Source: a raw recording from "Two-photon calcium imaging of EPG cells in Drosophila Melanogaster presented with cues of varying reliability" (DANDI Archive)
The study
The authors image EPG head-direction (compass) neurons in head-fixed Drosophila walking on an air-supported ball, with a visual stripe and/or wind as direction cues, and ask how cue reliability shapes the head-direction signal and how cues are combined and learned.

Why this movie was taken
It is one of many recordings, an excerpt not chosen for what it shows. Adult female, fly 22 (60D05/GCaMP7f), bright stripe in closed loop. Inverted gain (stripe moves the wrong way when the fly turns) ends an 800 s block at 19.8 s; normal gain follows. EPG axons tile the protocerebral bridge, which runs across the frame; each half maps the full circle of directions. GCaMP7f brightens with calcium. Top: fluorescence. Bottom: rise above each pixel's 20th percentile; leftover brain movement also shows there. Two-photon, mean of 12 planes, three volumes averaged per frame (about 0.33 s), 0 to 59.46 s, rigid in-plane motion correction, smoothed, rotated; scale not recorded. Stripe and fly are not visible. Recorded cumulative heading: 127° at 12 s, 319° at 13.5 s, 501° at 21 s, 458–508° until 39 s, 591° at 58.5 s.

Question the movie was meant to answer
How does activity along the bridge relate to the fly's turning before and after the gain switch?

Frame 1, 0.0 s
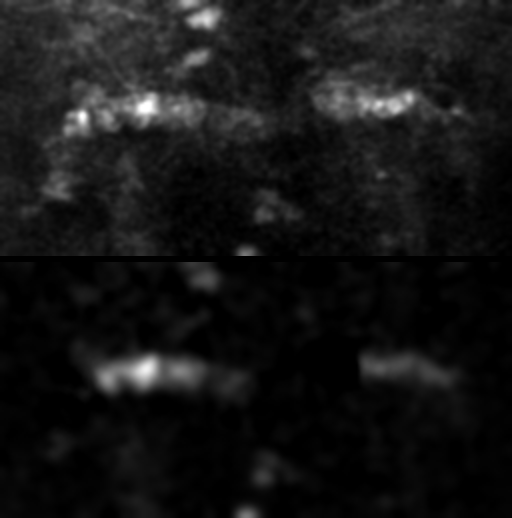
EPG neurons are the fly's compass cells. Each takes input in one wedge of the ellipsoid body and sends its axon to one glomerulus of the protocerebral bridge, so the full circle of headings is laid out once in each half. From other work, recurrent excitation and broad inhibition, including Δ7 neurons in the bridge, sustain one local bump of activity. PEN neurons shift it when the fly turns (PMC5440168), while visual ring neurons tether it to landmarks through plastic inhibitory synapses (PMC12724720). In the bridge that one bump should appear twice, moving together along both halves. Inverted gain sets these inputs against each other, because the stripe moves the wrong way for the fly's turn. The question is which input the bump follows, and whether that changes after 19.8 s.

The compass is active now, still under inverted gain. In one half, calcium is up in the mid-bridge axons, with weaker flanks toward the lateral end and the midline. The other half carries a dimmer rise from its middle outward, probably the partner bump; it stops abruptly on its medial side, as it would at a glomerular border. The dimness is relative to what each glomerulus can show, because signal differs several-fold along the bridge. One frame cannot tie this position to a heading or show rotation.

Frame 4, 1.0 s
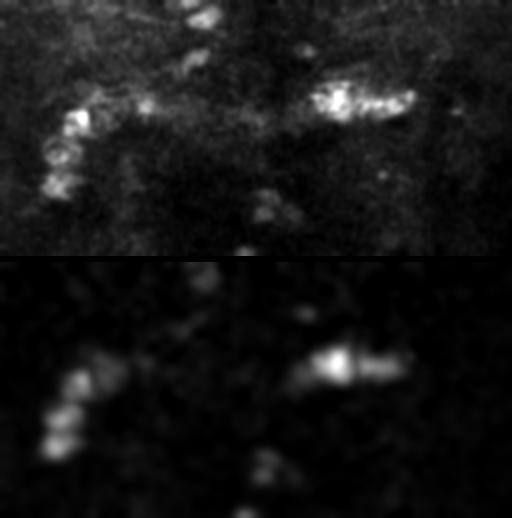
The compass signal rotates during this second. In one half of the bridge, calcium falls in the mid-bridge and medial axons and rises at the lateral end, where three glomeruli along the downward bend are now active. In the other half, the peak moves from middle glomeruli toward the midline while the outer flank fades. Both peaks travel the same way along the bridge, outward in one half and inward in the other, as expected of one heading represented twice. This strengthens the partner-bump reading.

The shift passes through neighbouring glomeruli over successive volumes, and nearby bright structures stay put, so brain movement is an unlikely cause. It covers about three glomeruli, near 135°, since each spans roughly 45°. Recorded heading rises only 27° by 1.5 s, so the bump moves much farther than the fly's net turn. Asymmetric PEN input during a turn may start the shift, but either the fly turned and came back between the sparse heading samples, or something else, such as the conflicting stripe acting through ring neurons, carried the bump on.

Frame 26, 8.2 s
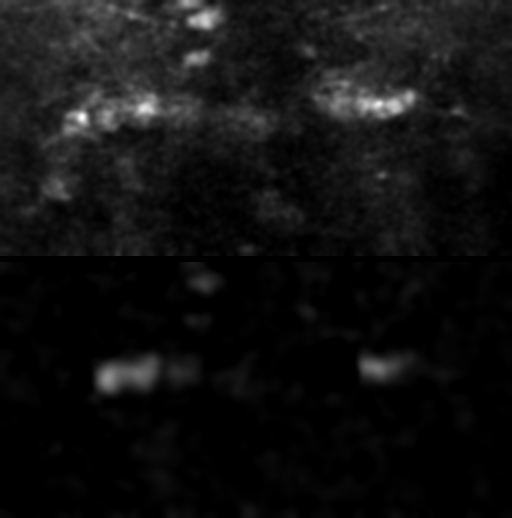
The compass bump moves on slightly, holds, weakens, and then re-forms at a different position although the fly barely turns. By 2.3 s calcium peaks at the lateral end of one half and in medial glomeruli of the other. This position persists while both copies dim, so drive to the whole network probably falls. In other work EPG bump size rises with turning speed (PMC12724720), so a fly that has nearly stopped turning would fit; cue conflict could also weaken it.

Between 5.2 and 6.5 s the lateral-end glomeruli fade where they are while mid-bridge glomeruli come up, and the partner peak moves outward. The bend glomerulus between the two sites never takes the lead. By 8.2 s the new position is settled but still weak, about 130° behind the old one. Recorded heading goes from 38° at 4.5 s to 63° and then 60° at 7.5 s, so the fly's net turn is small and in the opposite sense to the bump's change. This looks more like a handover than a turn tracked by PEN input. Ring-neuron input favouring a new position is a plausible cause, and drift of a weak bump is another.

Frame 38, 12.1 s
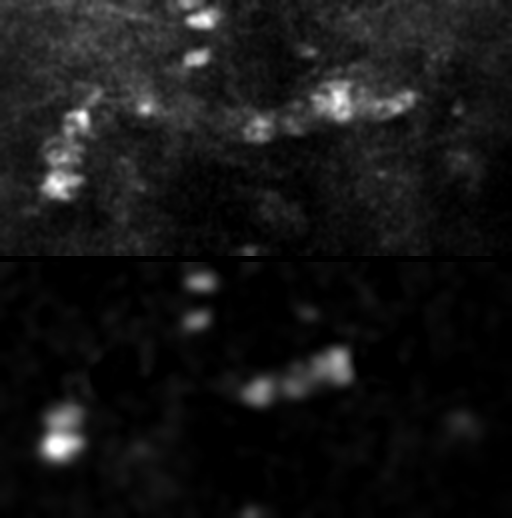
The compass bump strengthens, then rotates as a continuous sweep while the fly turns. It barely moves until about 9.5 s, when both copies brighten. Calcium then passes from mid-bridge axons through the glomerulus at the bend to the lateral end, while the partner moves from mid-half toward the midline. This is the same rotation sense as at 1.0 s, across roughly four glomeruli, about 170°.

Recorded heading is steady near 60° until 9 s, then reaches 108° at 10.5 s and 127° at 12 s. The bump therefore brightens and moves as turning resumes, which fits PEN input shifting it, but it covers more than twice the fly's 68° turn. Path integration alone would not predict that overshoot, and the inverted stripe moves the wrong way for this turn.

The bend glomerulus leads for over a second here, so the indicator can resolve a sweep at this speed, unlike the change near 6 s. The glomerulus near the midline may belong to either half, so wrap-around may be starting. Two spots beside the bridge brighten in place, perhaps EPG cell bodies.

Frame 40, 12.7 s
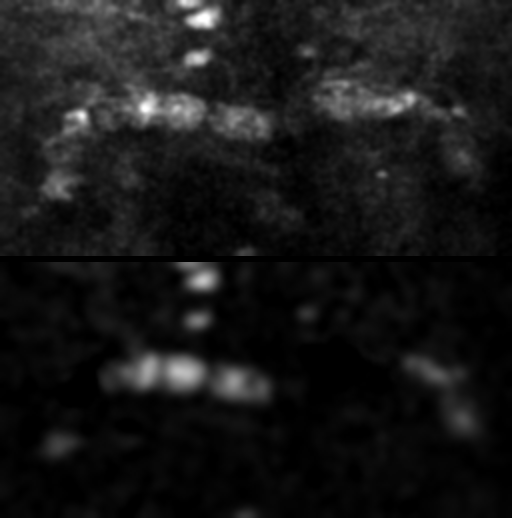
The compass bump wraps around the edge of the map and keeps rotating in the same sense, now during a recorded turn. In the half whose lateral end was active, calcium fades there as medial axons light up, reaching mid-bridge by 12.7 s. In the other half, medial axons fall silent while the bend and lateral axons rise. The ends of each half represent neighbouring headings, so this is a short step around the ring, about two to three glomeruli or 110°. It also shows that the midline glomerulus active at 12.1 s belonged to the first half.

At 12.4 s activity spreads over much of the bridge, but it is strongest, relative to what each glomerulus can show, in the medial axons of one half and near the lateral end of the other. Those glomeruli lie between the start and end positions, so the bump was caught mid-sweep, and a jump is unlikely. They only look dim because labelling or depth makes that part of the bridge weak. Heading rises 192° between 12 and 13.5 s, so a fast turn driving PEN input fits; stripe motion cannot be excluded from this interval alone.

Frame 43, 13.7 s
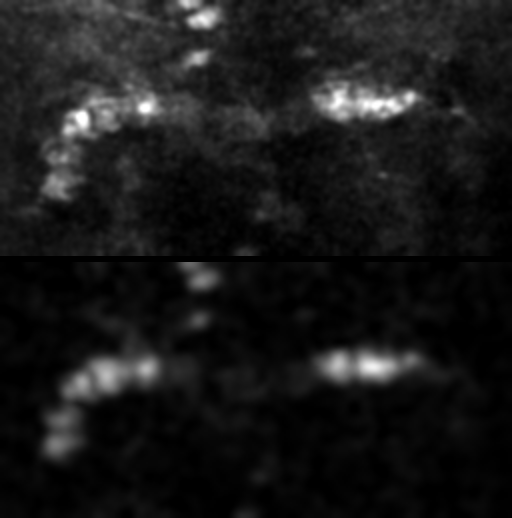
The compass keeps rotating in the same sense through the recorded turn, and now as a clear sweep. In the half where calcium had reached mid-bridge axons, the peak steps outward one glomerulus at a time, medial axons fall silent, and the bend and lateral end light up by 13.7 s. The partner bump moves inward from lateral axons to the glomeruli bordering the midline. This continuity favours a fast rotation over a jump at 12.4 s.

The sweep covers about two to three glomeruli, bringing the total since 12.1 s to roughly 225–270°. Heading rises 192° by 13.5 s, so the bump and the fly turn by similar amounts, given this coarse sampling. PEN input driven by turning would explain this, but a stripe moving equally far the wrong way could too.

The bump looks broad at 13.7 s, probably because GCaMP7f decay leaves a trail and the sweep speeds up after 13.4 s.

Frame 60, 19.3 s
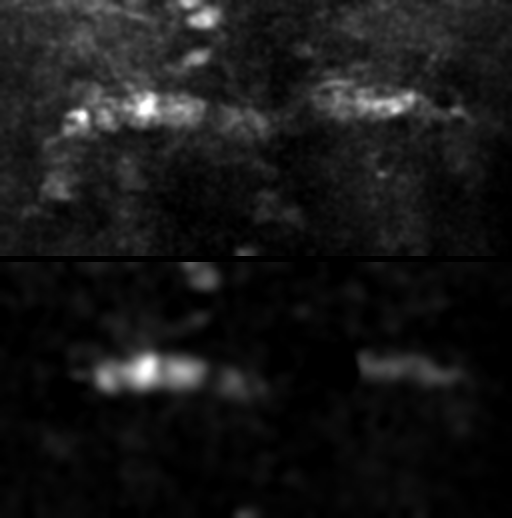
The compass first follows the fly, then loses its alignment with it just before the gain switch. Until 16.0 s calcium stays centred near the bend in one half and in medial to middle axons of the other. At 16.3 s the bump steps outward to the lateral end while its partner shifts toward the midline, and it is back by 17.0 s. Heading peaks at 373° at 16.5 s and falls to 328° at 18 s, and the bump goes back by a similar 45–50°, so PEN input from a small back-turn explains this part.

Between 18.3 and 18.9 s both copies dim and spread over five or six glomeruli, about twice the usual width. Activity then settles farther back, in mid-bridge axons of one half and more lateral axons of the other, about 95° from its 18.3 s position. Heading meanwhile rises from 328° to 433° by 19.5 s, which should have driven the bump the other way.

The glomeruli at the edge of the map do not light up in passing as they did at 12.4 s, so a missed forward lap is unlikely. A weak, broad bump pulled to a new position by the conflicting stripe could produce this slip, though nothing here reports the stripe's input. The partner's faintness at 19.3 s mostly reflects weak signal in its lateral axons.

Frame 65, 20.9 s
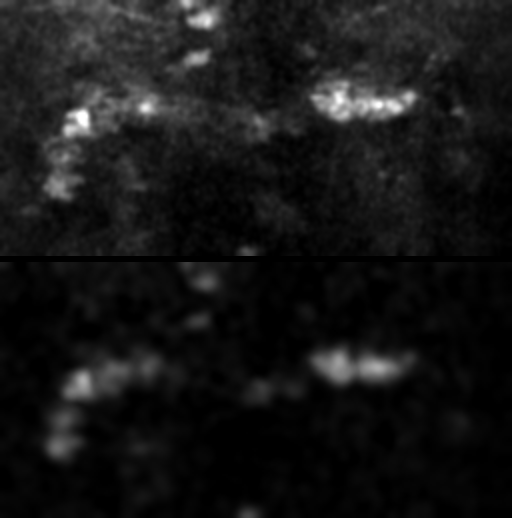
The compass now turns with the fly again, starting as normal gain begins. At 19.6 s calcium peaks in mid-bridge axons of one half and lateral axons of the other, the position it took after the slip. By 19.9 s the partner spreads inward, and by 20.3 s activity has moved to the bend of one half, with the lateral end joining, and toward the midline in the other. Rotation then slows, after about three glomeruli, near 130°, in the sense seen as heading rose.

Heading rises from 433° at 19.5 s to 501° at 21 s. Changing the gain should not move the stripe unless the fly turns or the stripe is repositioned, so this turn, acting through PEN input, probably drives the shift. The bump again travels farther than the fly.

The bump is now close to its position at 15 s, when heading was 342°, yet heading has risen about 160°. Bump and heading have therefore slipped by nearly half a circle, and almost all of that slip falls between 18 and 19.5 s, while the gain was still inverted.

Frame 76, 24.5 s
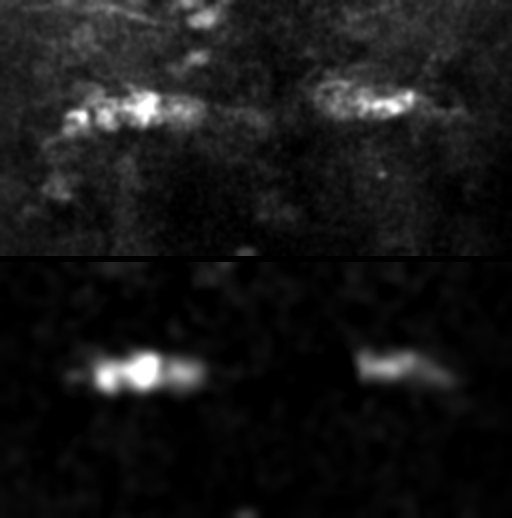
Under normal gain the compass swings to and fro, though the fly's sampled heading hardly changes. The bump goes briefly farther outward at 21.2 s, then falls back about 110° in one second as calcium leaves the lateral end of one half for mid-bridge axons. It returns toward the bend at 22.5 s, reaches mid-bridge axons again at 23.2 s while the partner moves outward, comes back by 23.8 s, and shifts again by 24.5 s. Glomeruli light in place and both halves move together, so brain movement does not explain this.

The later swings span about 65–80°, one and a half to two glomeruli. Heading reads 501°, 496° and 492° at 21, 22.5 and 24 s, so the net turn is tiny. From 22.5 s the bump stands at nearly the same place at each sampled time, and its excursions fall between samples. Small quick turns that are undone within a second, acting through PEN input, would fit; spontaneous hops of the bump remain possible.

The two spots beside the bridge fade slowly after a small rise near 21 s, when the bump came closest to the edge of the map.

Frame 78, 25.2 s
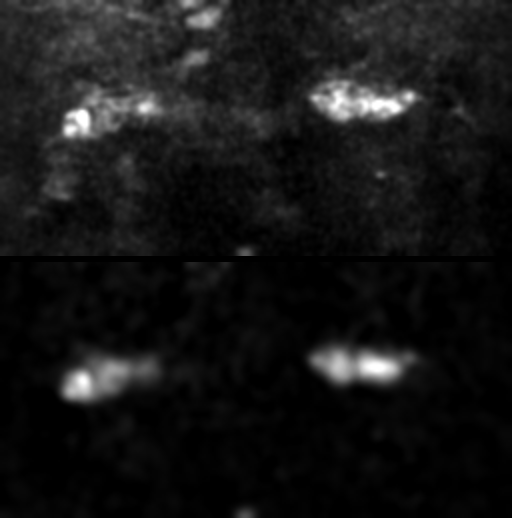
The compass swings back toward its earlier rotation sense, the one it showed while heading rose, and most of the movement comes in the last third of a second. At 24.8 s calcium is shared between the mid-bridge and bend axons of one half as the medial glomerulus fades; by 25.2 s the bend leads. In the other half the outer axons fall silent and the next glomerulus toward the midline switches on, across the same sharp border seen earlier.

The bump shifts by about 60°, between one and two glomeruli. Recorded heading is 492° at 24 s and 503° at 25.5 s, and the bump's net change between those times is also small, about 15°. The excursion is therefore a brief departure and return rather than a lasting shift. A small turn and counter-turn between heading samples, driving PEN input and now backed by the stripe, could explain it; the samples are too sparse to show such a turn.

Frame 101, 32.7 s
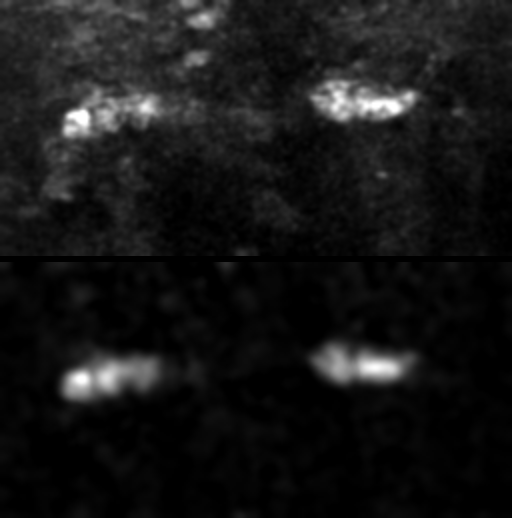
The compass keeps one average direction while the bump rocks quickly around it and stays bright. The largest outward step peaks at 28.1 s: mid-bridge axons in one half dim, faint calcium appears in the downward arm beyond the bend, and in the other half the glomerulus nearer the midline overtakes its outer neighbour. The bump is back within a second, and further swings follow, inward at 30.4 s, outward at 32.3 s and inward again by 32.7 s. Each covers about one to two glomeruli, roughly 40–80°, and both halves move together.

Recorded heading is 504° and 508° at 27 and 28.5 s, then 496° and 482°, reaching 458° by 33 s, and the bump's average position drifts the same way. Small turns acting through PEN input probably move the bump, while recurrent excitation and the now-consistent stripe keep it near the fly's heading; the frames cannot separate these contributions.

Unlike the dimming hold under inverted gain, this stretch keeps its amplitude, perhaps because the fly keeps walking or the cues agree. Several neighbouring glomeruli stay active with little net movement, so breadth alone does not indicate a fast sweep.

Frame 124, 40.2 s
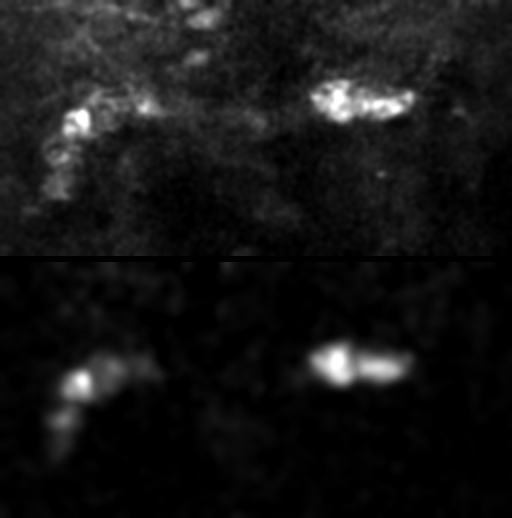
The compass follows the fly through small turns and then a larger one. Until 38 s the bump rocks every second or two between the bend and the mid-bridge axons of one half, and the glomerulus nearer the midline in the other half switches on and off in step. Swings are about 45–75°, so this is not a steady hold. Inward extremes come at 33.0, 35.9, 37.2 and 38.6–38.9 s, when the partner's inner glomerulus falls silent.

Recorded heading reads 458°, 477°, 471°, 496° and 468° from 33 to 39 s, and at those moments the bump moves in the matching direction each time and by similar amounts. By 40.2 s the bend leads again, the downward arm is active and the inner glomerulus is bright, a return of about 75° since 38.9 s. Heading jumps 81° between 39 and 40.5 s, so this return is a real forward turn, probably carried by PEN input with the stripe agreeing.

At 38.9 s the partner is much dimmer, as at 19.3 s in a similar position. This probably reflects uneven labelling or imaging depth along the bridge rather than a weaker heading signal.

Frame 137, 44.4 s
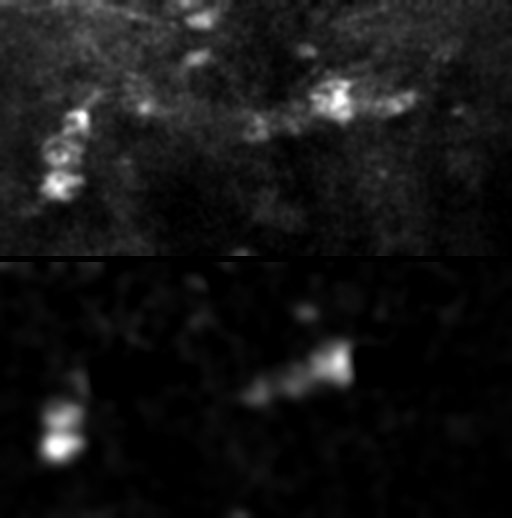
The compass rotates outward in two steps separated by a dimmer hold, in the sense it showed while heading rose. By 41.5 s calcium leaves the mid-bridge axons of one half for the downward arm, and the partner's outer glomerulus falls silent. Both copies then dim until 43.1 s and brighten by 43.8 s with the bump in place. By 44.4 s the lateral-end glomerulus dominates, while two dim glomeruli nearer the midline join the partner.

The net shift is nearly two glomeruli, about 75°. Recorded heading is already 549° at 40.5 s and stays at 549–551° until 43.5 s, so the bump finishes its first step about a second after the sampled turn and then holds with the fly. Heading rises again to 574° by 45 s, matching the second step. Forward turns driving PEN input, backed by the stripe, would explain both.

The dimming coincides with a fly that is not turning, and brightening precedes the next turn, again as if drive follows walking. Because the bump dims here under normal gain, inverted-gain conflict is not required for dimming during a hold. Forward walking speed is not shown.

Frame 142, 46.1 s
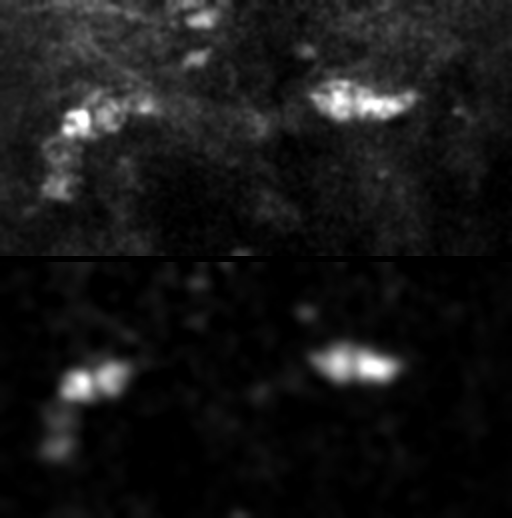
The compass finishes its outward rotation and then reverses, swinging back about two glomeruli, near 95°, in a second. Until 45.1 s the lateral-end axons of one half dominate and the partner bump shifts into two glomeruli nearer the midline. From 45.4 s the bend axons and then the mid-bridge axons light up as the lateral end fades, while the partner moves outward and its medial glomeruli fall silent. Neighbouring glomeruli activate in order, favouring a sweep over a jump.

Recorded heading falls from 574° at 45 s to 533° at 46.5 s, so a back-turn driving PEN input, with the stripe now agreeing, explains the direction. The fly may have turned farther back between samples, which would account for the larger swing of the bump.

The partner is dim at 45.1 s while the lateral end stays bright, again suggesting uneven signal along the bridge. The two spots beside the bridge rise a little when the bump is at its outermost, near the edge of the map, and fade afterward.

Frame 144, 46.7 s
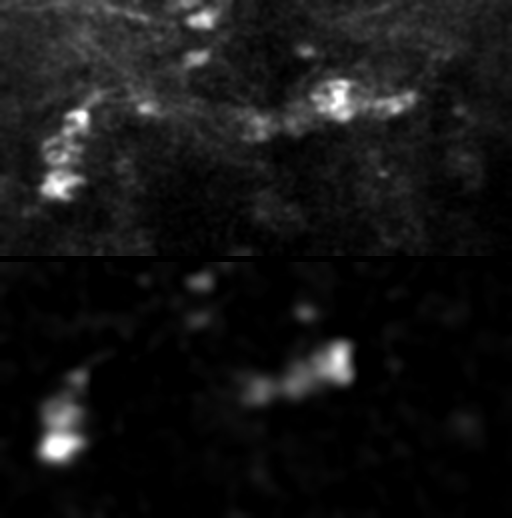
The compass reverses again, undoing most of the backward swing and returning close to its 44.4 s direction. In one half, calcium leaves the mid-bridge axons first, then drops at the bend as the downward arm and lateral end brighten. The partner loses its outer glomerulus, and two dimmer ones toward the midline join. Both copies therefore shift together by about 75–80°, nearly two glomeruli, in two-thirds of a second, with rotation in the sense seen as heading rose.

Recorded heading is 533° at 46.5 s, mid-return, and 545° at 48 s. The bump's positions at 45, 46.5 and 48 s keep the same offset from heading, so a quick back-turn and return by the fly, acting through PEN input, fits better than the stripe pulling back a displaced bump. The turn's extreme falls between samples, so this is not certain.

The mid-bridge axons go from bright to nearly silent within this interval, which shows how fast the indicator can clear here.

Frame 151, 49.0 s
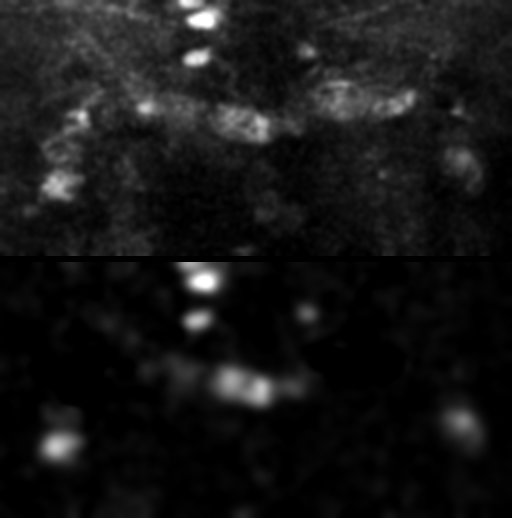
The compass holds the direction it returned to for about a second and a half, then rotates across the edge of the map in roughly a third of a second. Until 48.4 s the lateral-end axons dominate one half, with only small fluctuations in the partner. By 48.7 s the partner's inner glomerulus falls silent, a pair at the midline lights up, and the opposite lateral end joins. Activity at both lateral ends and at the midline is what one bump straddling the wrap-around should look like, not four separate signals.

The step covers about one and a half glomeruli, 55–65°, in the sense seen as heading rose. Yet recorded heading goes from 545° at 48 s to 535° at 49.5 s, a slight fall. A forward turn therefore does not obviously explain this step: unless the fly turned and came back between samples, the bump has moved away from the fly's heading even though the stripe now agrees with self-motion.

The two spots beside the bridge brighten sharply with the midline pair, as they did around the wrap-around at 12–13 s. If they are EPG cell bodies, they are probably tuned to that direction.

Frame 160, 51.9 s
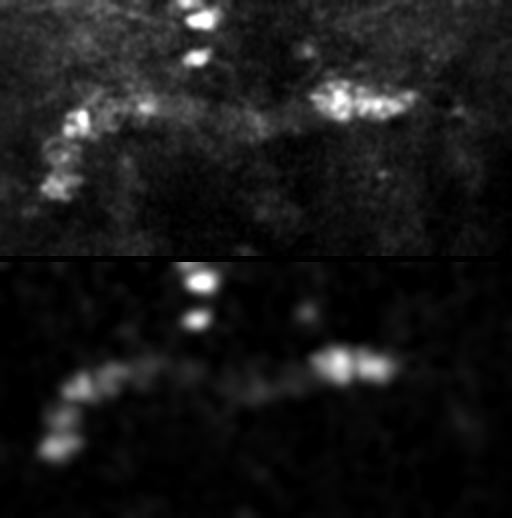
The compass stays near the edge of the map for about two and a half seconds, displaced from the fly's heading, then rotates back fast. By 49.7 s the partner's inner glomerulus lights up while the second lateral end dims; both changes undo by 51.0 s, when the midline pair leads again. The lateral end of the first half stays active throughout, so this is a wobble of one glomerulus or less. Recorded heading is 535° and 532° at 49.5 and 51 s, slightly lower than at 48 s, while the bump sits about 75° farther forward. A turn missed between samples cannot hold it there, so the compass had drifted or been pushed off the offset it had kept.

From 51.6 s the inner glomerulus brightens, and by 51.9 s its outer neighbour joins, the midline falls nearly silent, and the bend and mid-bridge axons of the first half switch on. The shift since 51.3 s is already about 110°, against the sense seen as heading rose. The first half is active over about four glomeruli, probably because the bump was caught mid-sweep.

The two spots are brightest while the bump sits near the wrap-around, supporting tuning to that direction.

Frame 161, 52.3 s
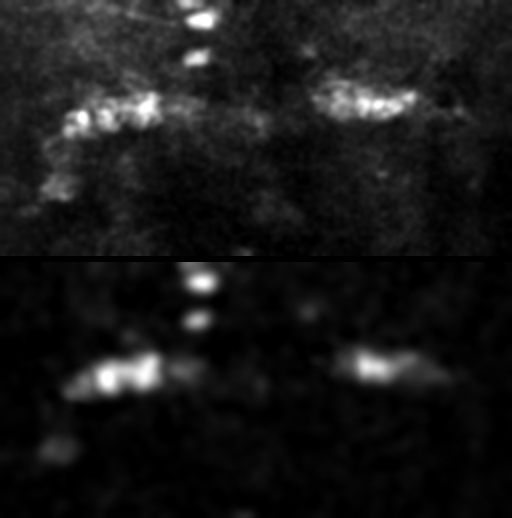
The compass continues its backward rotation, against the sense seen as heading rose, and both copies move together. In one half, the downward arm falls silent, the lateral end and bend dim, and two mid-bridge glomeruli become dominant, with faint calcium in their medial neighbour. The partner's inner glomerulus dims while its outer neighbour stays active and weak calcium extends farther laterally.

This adds about two glomeruli, near 95°, in a third of a second, and the backward swing since 51.3 s now totals between four and five, about 200°. Recorded heading falls only 69°, from 532° at 51 s to 463° at 52.5 s. A back-turn driving PEN input can explain the direction, but not the full size. The bump lands where it stood at 38.9 s, when heading was also near 468°, so the excess swing cancels the forward displacement held since 48.7 s. Visual input pulling the bump into register with the stripe is a plausible cause of that correction.

The two spots stay bright although the bump has left the wrap-around, as expected if calcium clears over seconds in cell bodies.

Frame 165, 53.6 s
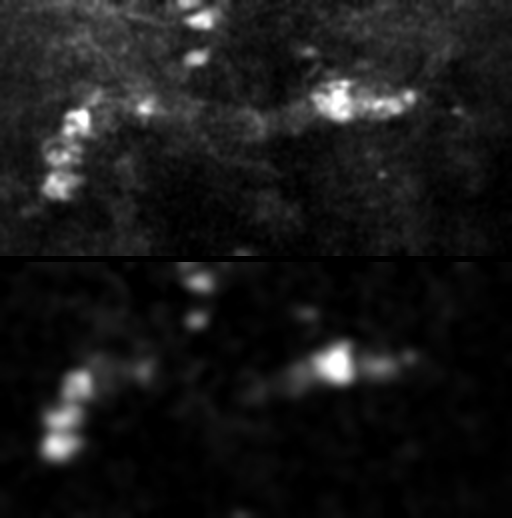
The compass pauses at the far end of its backward swing, then reverses and rotates in the sense seen as heading rose. At 52.6 s the bump edges slightly farther back, with calcium concentrated in the mid-bridge axons of one half and the partner extending laterally. By 52.9 s this has begun to undo. At 53.3 s the bend leads and the partner's inner glomerulus switches on; by 53.6 s the downward arm and lateral end are active, the mid-bridge axons are nearly silent, and the inner glomerulus dominates its half.

The return covers about two to three glomeruli, nominally 90–135°, mostly in two-thirds of a second. Recorded heading rises from 463° at 52.5 s to 550° at 54 s, so a forward turn driving PEN input explains it. The bump comes back to where it stood at 42–43.5 s, when heading was also near 550°, rather than to the displaced position it held at 51 s. The compass is thus again reading the fly's heading with its earlier offset, as expected once turning input and the stripe agree.

The two spots dim gradually through 53.3 s, favouring slow calcium clearance if they are cell bodies.

